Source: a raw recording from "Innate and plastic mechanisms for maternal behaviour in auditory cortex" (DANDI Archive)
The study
Virgin female mice can learn to retrieve isolated, calling pups while co-housed with a mother and litter. The authors imaged calcium in excitatory or inhibitory neurons of female auditory cortex while playing pure tones, pup calls and calls morphed in tempo, to ask how much of the cortex's sensitivity to pup calls is innate and how experience and oxytocin shape it.

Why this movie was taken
It is a baseline recording from mouse NV39 (C57BL/6), a pup-naive virgin, before co-housing; the same mouse was also recorded at later stages. Pure tones in half-octave steps were played, but sound times are not stored. Two-photon imaging in vivo of a calcium indicator (not named) in excitatory neurons; a cell brightens as calcium rises with firing. One grey panel, 232 frames about 0.26 s apart, 0 to 59.14 s, cut from raw frames 603-836 of 1450. Each frame is a running mean of 3 frames (0.8 s), lightly smoothed, so fast changes are blurred. Contrast is fixed. Motion and bleaching are not corrected, so shifts of the whole picture may be tissue movement. Scale is not recorded; the picture may be rotated or mirrored.

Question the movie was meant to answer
Which neurons, if any, change brightness while tones are played, when, and how are they distributed over the field?

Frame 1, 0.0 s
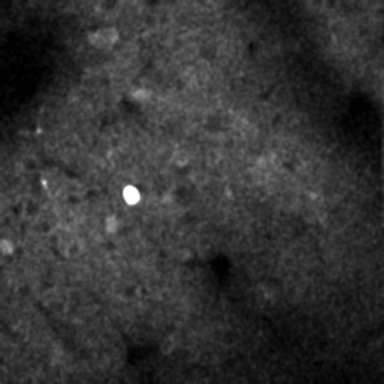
Excitatory neurons of the auditory cortex, probably in the upper layers, sit here in a dense neuropil of their own dendrites and axons. Thalamic and intracortical inputs normally drive them. When a tone falls within a cell's receptive field, spikes open voltage-gated calcium channels, and the indicator brightens within a fraction of a second, then fades over a second or so as calcium is cleared. In mouse auditory cortex generally, neighbouring upper-layer cells often prefer different frequencies (PMC7331716) and many respond unreliably, so sparse, scattered activity is expected. This recording asks how a pup-naive virgin's cortex handles plain tones before maternal experience.

At this moment most cells appear to be at low calcium: many somata are barely distinguishable from the neuropil or show as darker gaps, which could also be unlabelled cells or small vessels. A few somata stand out modestly, and small bright points on the side nearer one vessel shadow are probably dendrites or axonal swellings. One compact cell is saturated. It may be firing strongly, expressing heavily, or unhealthy and indicator-filled, and a single clipped frame cannot say which. Broad dark bands are probably surface vessels absorbing light. One frame cannot separate activity from resting brightness.

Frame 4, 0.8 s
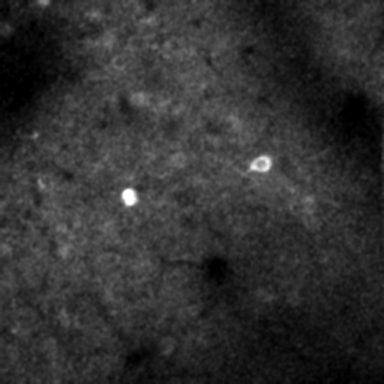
One excitatory neuron probably fires a burst here. Its soma is only a faint disc at 0.5 s, then abruptly becomes a sharp ring with a tapering process, probably the base of a dendrite, leading away toward the saturated cell. Spikes would open voltage-gated channels, and calcium would spread through the cytoplasm around the nucleus. The dim centre suggests that the indicator is largely excluded from the nucleus, as in healthy expressing cells. No other soma brightens comparably, fitting sparse recruitment, although a tone response cannot be told from spontaneous firing without sound times.

The tissue also shifts by about a tenth of a soma's width or more, probably with some change in depth: several modestly bright somata fade. Those fadings are therefore not evidence of calcium falling. Refocusing may have helped reveal the ringed neuron, but its doubling in brightness within half a second, against a gradual shift, favours real activity. The compact cell is beginning to dim, and its saturated core shrinks by more than half. That could be calcium falling after earlier firing or a different slice through the cell; it still shows no dark nucleus.

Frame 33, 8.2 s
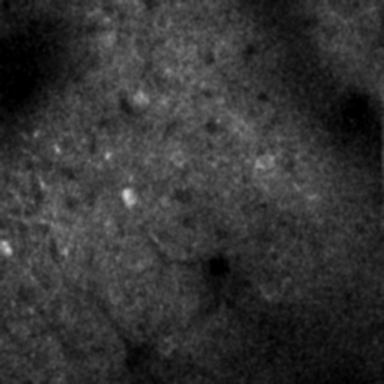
The ringed neuron keeps firing or fires again, then stops and clears its calcium. Its soma saturates by 2.0 s, is still saturated at 3.3 s, falls sharply by 4.6 s and is near neuropil level by 8.2 s. This fits spike-driven calcium entry followed by pumping and extrusion; clipping hides the true peak. A process on its far side appears faintly at 2.0 s, probably a dendrite sharing the calcium rise. The steadier soma beside the dark gap argues against defocus as the main cause.

The compact cell was probably active too, because its brightness is not fixed: it dims smoothly to less than half by about 6 s, losing its saturation on the way, and partly recovers by 6.9 to 7.2 s. The two cells peak at different times, suggesting separate drives rather than one shared burst.

By 8.2 s, a soma at the field's edge and nearby small points brighten. These could be active cells and neurites, but tissue movement may contribute. Most neurons remain quiet, and no link to tones can be established.

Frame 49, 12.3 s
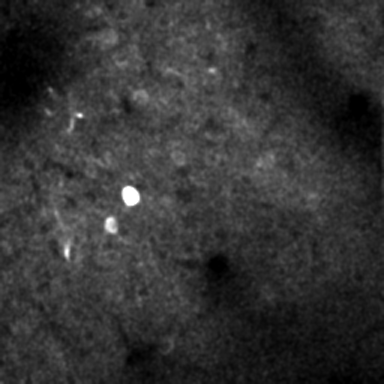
The compact neuron fires again, harder, and a neighbour joins it. The compact soma dims through 9.0 s, brightens by 10.2 s and is saturated from 11.0 to 12.3 s, so calcium probably enters with continuing spikes faster than pumps clear it. The neighbour is a different cell from the ringed neuron, which lies far across the field and stays at rest. It is barely visible at 10.2 s, clear at 11.0 s and brighter at 12.3 s. The overlapping rises allow a shared input, but chance is possible.

The soma at the field's edge fades by 10.2 s, as expected if a brief burst ended. Short processes brighten at several sites. One is an elongated body with a thin process beyond the neighbour; another is a branched neurite near the vessel shadow that climbs smoothly from about 10.5 s to 12.3 s. They are probably active dendrites, axons or a grazed soma, because they rise gradually with the two somata while the tissue stays nearly still. The steadier soma beside the dark gap changes little, and most neurons stay quiet.

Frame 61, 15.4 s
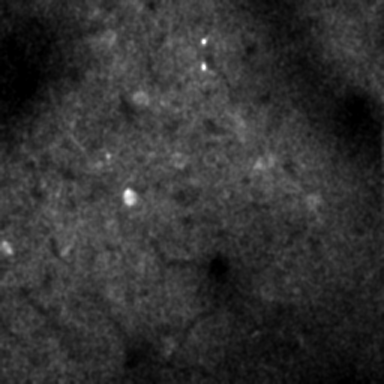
The firing episode ends and calcium is cleared, while different neurites take over. The compact neuron's neighbour loses about half its rise in a second and is close to neuropil level by 14.3 s. The elongated body beyond it fades alongside, and the branched process peaks near 12.8 s and then declines, as expected when spiking stops and pumps and exchangers extrude calcium. The tissue moves by about a tenth of a soma's width near 13.3 s and returns within a second, which may distort single frames but not a decline lasting two seconds; the soma beside the dark gap keeps its brightness. The compact neuron stays saturated longer, then shrinks to a partly unsaturated core by 15.4 s. It may have started with more calcium or kept firing; clipping prevents comparing their clearance rates.

Two bright points appear together by 14.8 s, far from these cells. Their synchrony suggests two parts of one active dendrite or axon crossing the plane. A cell at the field's edge, the one seen at 8.2 s, also brightens from 14.8 s. Activity thus remains sparse and staggered, with no broad response.

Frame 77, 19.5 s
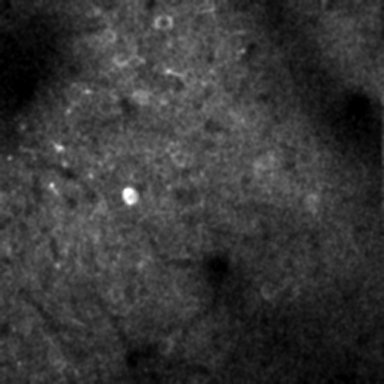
Activity passes between small groups of cells, then recruits a more widespread set at the end. The compact neuron dims at 16.1 s, saturates at 16.6 s, dims again by 18.2 s and is saturated once more at 19.5 s, so it probably fires in repeated bursts, with calcium only partly cleared between them. The edge cell fades by 17.4 s and the paired points by 16.1 s, as expected for brief bursts. At 18.2 s two other somata brighten, one with a short process, then fade over about a second.

From 18.7 to 19.5 s a ringed soma with a dark nucleus, a second ring near it and many scattered neurites light up while the compact neuron peaks. The diffuse neuropil brightens with them by nearly a tenth, which suggests a shared input reaching many processes at once, perhaps a tone or a spontaneous network event. The tissue hardly moves and dark landmarks keep their contrast, so refocusing is an unlikely main cause; one of the neurites had already flared in the same place at about 8.4 and 10.7 s. Most somata still stay quiet.

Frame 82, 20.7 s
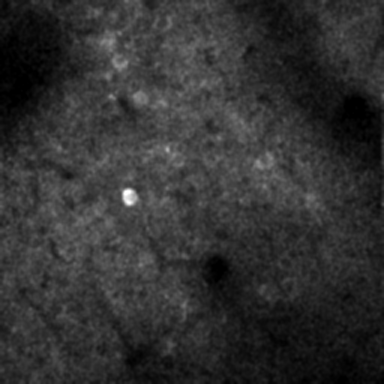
The mixed group of neurites and somata, and the diffuse neuropil with it, falls quiet within about a second, as expected if a brief shared drive ended and calcium was extruded. The soma with the dark nucleus is already fading by 20.0 s and near its resting level by 20.7 s. The neurites near the small vessel gain a few more bright points at 19.7 s and are nearly gone by 20.7 s. A different thin process with a bright swelling appears at 20.0 s, is clearest at 20.2 to 20.5 s and then fades, probably a dendrite or axon lying in the plane. A neighbouring soma, a clear ring from 19.7 s, peaks about 19.7 to 20.0 s and then dims more slowly, so cells clear their calcium at different rates.

The compact neuron dims to 20.5 s, then is saturated again by 20.7 s, probably because it fires again. Its bright outline shrinks as it dims and grows back as it recovers, while the tissue stays nearly still and dark landmarks keep their contrast, so refocusing is the weaker explanation.

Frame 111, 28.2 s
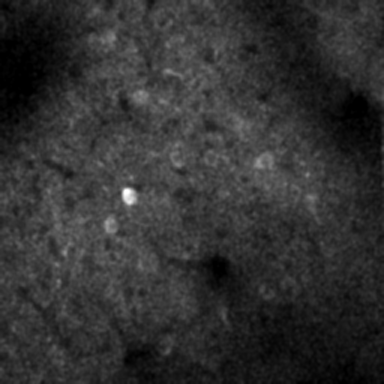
The compact neuron and its neighbour each go through another round of probable firing, but only loosely in step. Both are bright at 22.0 s, when the neighbour also shows a thin process, probably a dendrite filled by the same calcium rise. The neighbour fades by 23.3 s and is lost in the neuropil by 24.6 s, while the compact cell is still saturated at 23.3 s and dims only afterwards. At 26.9 s the compact cell is saturated alone; at 28.2 s it is dimming as the neighbour reappears as a faint ring. Partly shared input with separate additional drive would fit, as would chance overlap.

Neurites flicker elsewhere: short processes near the vessel shadow at 25.6 s, one beyond the neighbour at 26.9 s, and a thin one far away at 28.2 s. These are probably brief local activity in dendrites or axons. Several dim ringed somata also look clearer at 28.2 s, but their dispersed, weak change could be refocusing. No broad response appears.

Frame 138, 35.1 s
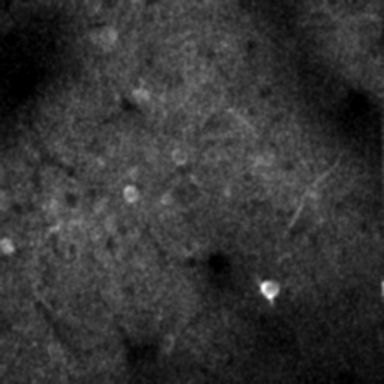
A previously quiet excitatory neuron probably fires a strong burst at the end of this interval. Beyond the dark vessel shadow, it is at most a faint ring through 33.8 s, but by 35.1 s its cytoplasm is intensely bright around a dimmer nucleus, with short stubs that are probably dendrite bases filling with calcium. A soma at the field's edge brightens from 33.8 s, and another at the opposite edge appears by 35.1 s, so a shared drive is possible.

The focal plane probably also shifts: long thin neurites come into view as the compact neuron's neighbour and another ringed soma fade. One neurite points roughly toward the bright soma, but no connection is visible. Refocusing alone poorly explains so large a jump in a cell already faintly visible.

The compact neuron dims to 31.7 s, partly recovers by 33.8 s, then fades, suggesting a weaker burst, though the last step may be movement. A neurite point flares at 32.8 s and then fades. Most somata stay quiet.

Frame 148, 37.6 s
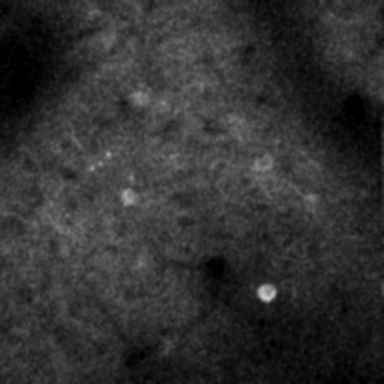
The excitatory neuron beyond the vessel shadow drives its burst to a peak, then begins clearing calcium. By 35.6 s its soma is saturated and angular, with tapering stubs that are probably dendrite bases, suggesting a pyramidal cell; it stays so at 35.8 s. From 36.4 to 37.6 s the soma dims gradually and the less bright nucleus reappears, as expected if firing slows while pumps and exchangers remove calcium. Its rounding and lost stubs more likely reflect a depth shift, because the long neurite and a central ringed soma vanish at the same step while another ring appears, as the tissue slips back toward its earlier position.

The cell cut by the nearer field edge follows the same course, rising from 34.8 s, peaking with this neuron at 35.6 s and fading by 37.6 s, so a drive shared by the two is possible. The cell at the opposite edge was already fading by 35.3 s and followed its own course. A row of points emerges from 36.9 s, with three distinct by 37.6 s, probably varicosities along one active axon, though spines or refocusing are possible. Most somata stay quiet.

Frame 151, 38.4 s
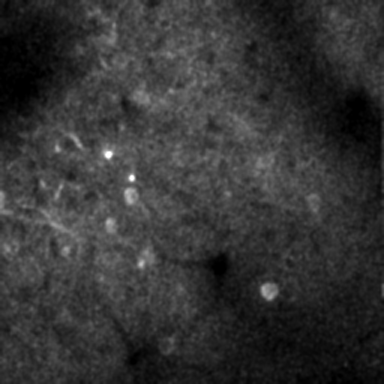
A cluster of neurites and somata on the near side of the vessel shadow becomes visible together, partly because the tissue moves and partly because of real firing. A long neurite, several short ones and somata sharpen over about half a second, while a ringed soma across the field fades and the vessel shadow shifts slightly. Such mixed gains and losses fit refocusing. Yet the compact neuron and its neighbour brighten again in the same half second and the diffuse neuropil rises slightly, which suggests that some drive reaches this group as well.

Two compact structures change more strongly: both are weak points at 37.6 s and saturated by 38.1 s. They are much smaller than somata and sit where points had flashed before, one at about 8.2 and 15.6 s and the other at 3.3 s, so they are probably fixed dendrites or swellings with rising calcium, although movement may sharpen them. One was the end of the earlier row; its companions fade as it brightens, which weakens my reading of a single active axon.

The neuron beyond the vessel shadow keeps dimming, consistent with continued calcium clearance, but movement may contribute.

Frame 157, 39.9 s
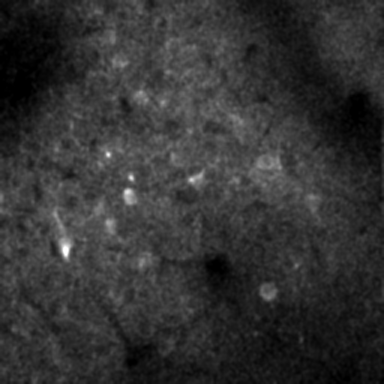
One neuron near the long neurite probably fires. Its soma is a weak ring at 38.4 s, has a bright core by 38.9 s and is saturated from 39.2 s, when a straight process appears, probably a proximal dendrite sharing the calcium rise. It is not the compact neuron, which lies some distance away. Its place and its process match the elongated body that lit up with the compact neuron at 12.3 s and flared again at 32.8 s, so it is probably a cell that is repeatedly active.

Around it, the long neurite disappears by 39.2 s, short neurites fade, and the ringed soma across the field that was lost by 38.4 s returns. This reversal supports tissue movement, now settling. The compact neuron, beside the two compact structures, changes from a ring to a filled, brighter profile at 38.9 to 39.4 s and then dims, probably a modest burst. Those two structures fade gradually, as expected for calcium clearance.

The neuron beyond the vessel shadow keeps dimming while its outline hardly changes, fitting continued calcium clearance. A small structure mid-field brightens from 39.7 s, perhaps part of an active soma or dendrite. Activity remains sparse and staggered.

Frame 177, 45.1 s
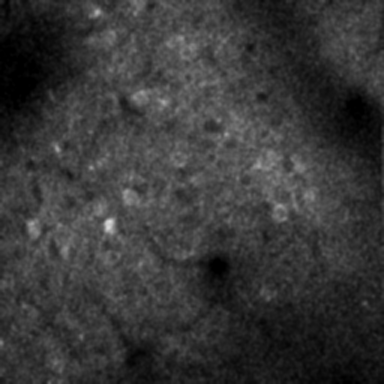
Three neighbouring neurons probably fire together here, the clearest sign so far of a locally shared drive. The compact neuron and its neighbour are dim at 40.7 s and saturated by 41.7 s. The neighbour also shows a long thin process, probably a dendrite or axon filled by the same calcium rise. The neuron with the straight process rebrightens with them, and the branched neurite near the vessel shadow climbs from about 40 s. These are the same structures that lit up together near 12 s, so the group probably shares an input or is connected. All then dim at different rates as calcium is cleared; the neighbour is still bright at 45.1 s after a small second rise near 44.3 s. Without sound times, this could be a tone response or a spontaneous event.

The mid-field structure is probably a soma: it swells to saturation at 40.5 to 40.7 s, earlier than this group, and is almost gone by 43.3 s. The neuron beyond the vessel shadow fades smoothly to near neuropil level, as continued extrusion would predict. At 45.1 s a soma near the field's edge and new rings across the field are just starting to brighten, with the diffuse neuropil.

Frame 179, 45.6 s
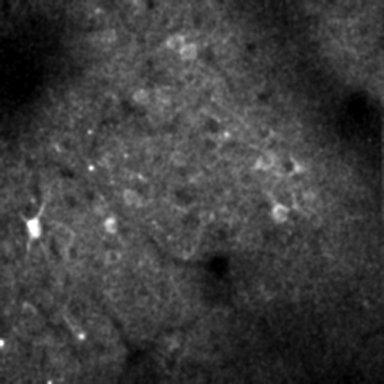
A brief network event sweeps much of the field, and one excitatory neuron near the field's edge probably fires a strong burst within it. Its soma is already modestly bright at 45.1 s, then saturates within half a second as at least four thin processes appear around it. These are probably proximal dendrites, where back-propagating spikes would open calcium channels. Clipping hides its nucleus and true peak.

Over the same half second, two touching somata, a ringed soma on the opposite side and one beside a dark gap brighten, and bright points appear across the field, one at the end of a thin process. The diffuse neuropil rises too, to roughly a fifth above its level at 44.8 s, in nearly all the tissue but not in the vessel's dark core. In visual cortex, neuropil signals pool many axons and dendrites and vary together over hundreds of micrometres (PMC5519560), so a shared input, perhaps a tone or a spontaneous or arousal-linked event, is likely. Dark gaps and vessels keep their places and contrast, which argues against a large change in depth. The compact neuron's neighbour stays bright from its earlier burst.

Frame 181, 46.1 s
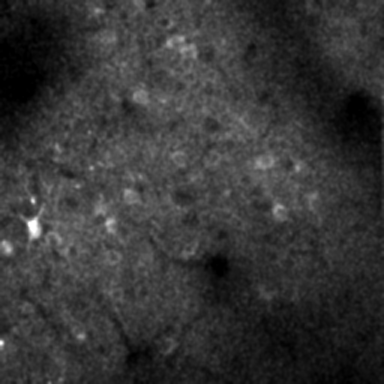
The bursting neuron near the field's edge keeps its calcium high, while the broader event around it subsides. Its soma stays saturated through 46.1 s, so it may still be firing or may simply not have cleared its calcium yet; clipping hides which. Its long process shortens and its thinnest ones fade, as thin dendrites, with much membrane for their volume, may clear calcium sooner than a soma, though a small depth shift could also remove them.

The diffuse neuropil loses most of its rise within about half a second, and bright points across the field, the process beside the dark gap and the ringed soma on the opposite side fade with it. Dark gaps and vessels keep their places and contrast, so this is better read as the end of a short shared drive than as refocusing. A weak ring beside the bursting cell begins to strengthen.

Close to the bursting cell, a soma at the field's edge rises from barely visible to bright, and a point above the cell, perhaps a dendrite, strengthens. That edge soma is the one seen near 8.2 and 15 s, so it is probably firing again, slightly later than the main event.

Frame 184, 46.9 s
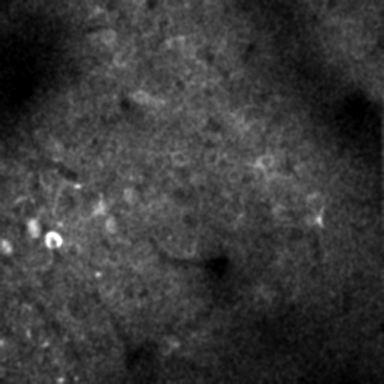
Firing probably passes from one excitatory neuron to its immediate neighbour. The weak ring noted beside the bursting cell brightens steadily from 46.3 s and is saturated by 46.9 s, with calcium filling the cytoplasm around a still-dark nucleus. Because its outline was already in view and hardly changes size, calcium entry with spikes explains the rise better than refocusing; the running mean may stretch an abrupt onset into this ramp. The staggered timing could mean different tuning or separate inputs, and does not show that one cell drives the other.

The earlier bursting cell loses saturation by 46.6 s and keeps dimming, as expected if calcium is being cleared, and its processes vanish. A second, weaker rise of the diffuse neuropil accompanies the ringed cell, strongest on this side of the field, so local processes are probably driven too. A thin process above the ringed cell and a tapering soma nearby become clearer with it. A nearby capillary shadow stands out more, which brighter neuropil around it could explain; a small depth shift is possible. Across the field, a small branched structure brightens from 46.6 s, perhaps an active dendrite or the edge of a soma.

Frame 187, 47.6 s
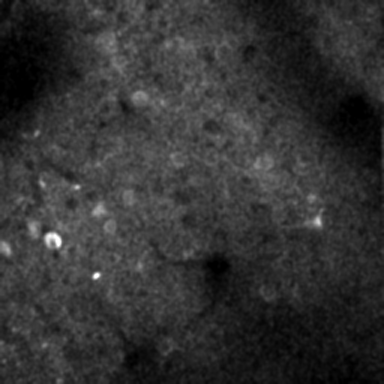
The ringed neuron holds high calcium for most of this interval and only begins to clear it at the end. Its cytoplasm stays saturated through 47.4 s and dims partly by 47.6 s, still around a dark nucleus, so continued firing or slow extrusion could sustain it. The neighbour that burst first keeps dimming, as expected if it has stopped firing.

A small isolated point near these cells strengthens from 47.1 s and is a saturated oval by 47.4 s. It is much smaller than a soma, so it is probably a dendrite or swelling with rising calcium, though a bright structure entering focus would look similar.

Across the field, the branched structure peaks around 47.1 to 47.4 s, then shows as a triangle with a long thin process, making a pyramidal soma's edge or a dendritic branch point likelier. Elsewhere, a tapering soma dims from its peak and loses its process, as calcium clearance would produce. The diffuse neuropil returns to its usual level by 47.6 s, so the second, one-sided wave of activity ends here, while dark gaps and vessels stay in place.

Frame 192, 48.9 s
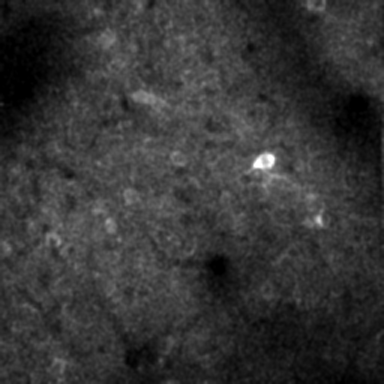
Activity shifts across the field: the ringed neuron that burst in the opening seconds probably fires a strong second burst while the earlier-active group near the edge clears its calcium. Its soma, which had rested at low calcium since about 8 s, stays in view as a dim disc through 48.1 s, brightens slightly at 48.4 s, jumps at 48.6 s and is largely saturated by 48.9 s around a less bright nucleus. Because it was already visible at the same size, calcium entry with spikes explains this better than refocusing. One end tapers, suggesting a dendrite base and a pyramidal cell. A thin branched process beside it brightens in step, possibly its own dendrite, though no clear connection shows.

The other ringed cell, near the edge, dims steadily to a faint ring, still with a dark nucleus, as expected if firing stopped and calcium was extruded. The isolated point is nearly gone by 48.6 s, and the neighbour that burst first fades too.

The triangular structure loses its long process, dips and partly recovers by 48.9 s, which suggests a second burst beginning. The soma beside the dark gap elongates, perhaps through a neurite beside it.

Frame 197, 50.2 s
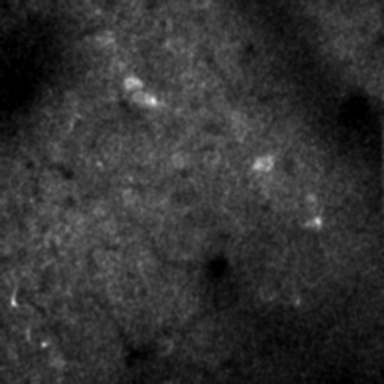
The ringed neuron that burst at 48.9 s stops firing and clears its calcium, while a pair of touching neurons elsewhere probably becomes active. Its soma is still largely saturated at 49.2 s, then dims steadily to a modest patchy profile by 50.2 s. It stays in place at much the same size, favouring extrusion over defocus. The branched process beside it fades sooner, by 49.4 s, as a thin, quickly clearing dendrite might, or by leaving the plane.

The soma beside the dark gap brightens mainly at one pole, peaking around 49.4 to 49.9 s. That could be calcium in a dendrite base, or an overlapping neurite. Its neighbour emerges from 49.7 s and strengthens to 50.2 s, so the two are staggered.

The triangular structure brightens and regains its processes by 49.4 s, its second rise, then fades. The diffuse neuropil also rises by about a tenth to 49.4 s and falls back by 50.2 s, so these events ride on a third, weaker wave of shared activity. Distant neurites appear together at 49.7 s; firing could explain them, but the tissue does shift slightly near 50 s, so movement may contribute.

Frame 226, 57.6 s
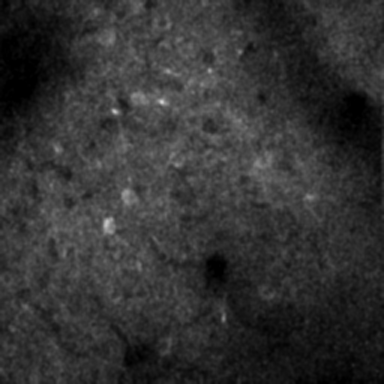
The local network goes quiet, then the compact neuron and its neighbour probably become active again. By 51.5 s the upper cell of the touching pair has faded almost into the neuropil, and the ringed neuron that burst at 48.9 s dims further by 52.7 s, as expected as calcium is cleared. Weak rings and vessel shadows stay visible and landmarks are sharp, so the lull is probably not just defocus.

At 53.8 s a branched neurite lights up beside the ringed neuron, with fainter ones elsewhere, and is gone by 55.0 s. The diffuse neuropil rises with it by about a tenth and falls within a second, while dark landmarks hold still, so a brief shared drive is likelier than refocusing. The soma hardly rebrightens, so the neurite may be another cell's dendrite or a local dendritic event.

Mid-field, the compact soma, long dim, brightens modestly by 56.3 s and stays so, while its neighbour is weak then and strongest at 57.6 s. Their staggered rises suggest partly separate drives. Scattered neurite points also appear at 57.6 s; one lies just beyond the soma beside the dark gap, favouring a dendrite or overlapping neurite as the source of its earlier bright pole.

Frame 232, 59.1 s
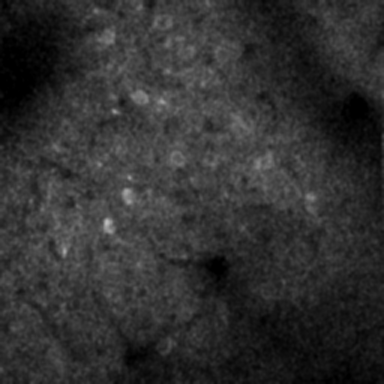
The compact neuron and its neighbour fire on together a little longer, then begin clearing calcium. The neighbour, the brighter soma, climbs to near saturation by 58.1 s and the compact one peaks around 58.4 s; both then dim gradually to 59.1 s without disappearing. The elongated cell beyond them, active with them at 12 and 42 s, peaks at 58.4 to 58.6 s. This recurrence makes a common drive or connection more plausible than the separate drives I suggested at 57.6 s.

The diffuse neuropil rises by nearly a tenth to 58.1 s, and scattered neurite points strengthen with it; most fade by 59.1 s, as expected if calcium entered thin dendrites or axons and was quickly extruded. A ring with a dark nucleus and a short neurite light up where they did at 19.5 s, so the same structures are being recruited again rather than new ones sliding into view. Dark landmarks keep their contrast, giving no sign of a depth shift.

Most somata stay quiet to the end. The activity comes as a brief, partly shared event in a small set of cells, and no link to tones can be shown.

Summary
Excitatory neurons in this naive auditory cortex probably fire sparse bursts, some alone and some within brief shared events. Spikes let in calcium, which brightens the cytoplasm and sometimes nearby processes, then fades over one to a few seconds as it is extruded. A ringed neuron burst from 0.8 to about 4 s and again at 48.6 s. A compact neuron was saturated at 0 s, dipped and recovered repeatedly to 28 s, rose again near 42 s and was almost at rest by 50 s. Its neighbour, an elongated cell and a branched neurite repeatedly joined it, near 12 and 42 s, and the neighbour also at 22, 28 and 58 s. A neuron beyond the vessel shadow peaked at 35.6 s and cleared over several seconds. Adjacent edge cells peaked in turn near 45.7 and 47.1 s. The diffuse neuropil, pooled from many axons and dendrites, rose by about a fifth at 45.6 s and by a tenth or so at 19.7, 47, 49.3, 53.8 and 58.1 s. Most somata stayed quiet. Tissue movement is clear near 1, 13, 35 to 38 and 50 s, but not at the main neuropil rises.

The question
The movie answers partly. It shows which cells brightened and when, but not whether tones drove them. The firmest cases are the ringed neuron (0.8 to 4 s and 48.6 to 50.2 s), the compact neuron (0 to 28 s and 42 s), the cell beyond the vessel shadow (35.1 to 38.4 s) and the ringed edge cell (46.3 to 48.9 s), because their somata stayed in place as they changed. Some fifteen to twenty somata brightened at least once. They were scattered, with several neighbouring groups on the side of the field holding the compact neuron and a smaller number across it. The neuropil did show field-wide rises, largest at 45.6 s. Sound times and unclipped, motion-corrected traces are needed to establish tone responses or tuning.

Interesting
1. The compact neuron, its neighbour, the elongated cell and a distant branched neurite brightened together more often than chance: pair correlations were 0.4 to 0.7, and at most a few per cent of time-shifted controls reached them. They probably share input or connections. Confidence is moderate, because one minute holds few events. Longer recordings aligned to sounds would test it.

2. The compact neuron often looked evenly filled, without a dark nucleus, yet changed strongly. Clipping may hide its nucleus, the slice may miss it, or the indicator may have entered it, which in other work makes cells respond abnormally (PMC9699699). I am sure that it changed, but unsure why. Unclipped imaging through depth, with cell-attached recording, would help.

3. The neuropil brightened as a whole, with landmarks still, at 45.6 s. This could be a tone reaching many inputs, a spontaneous event or an arousal change; in another recording of this mouse neuropil rose when the tissue moved, so behaviour may matter. Confidence that it is neural is moderate. Sound times, pupil and running records would separate these.

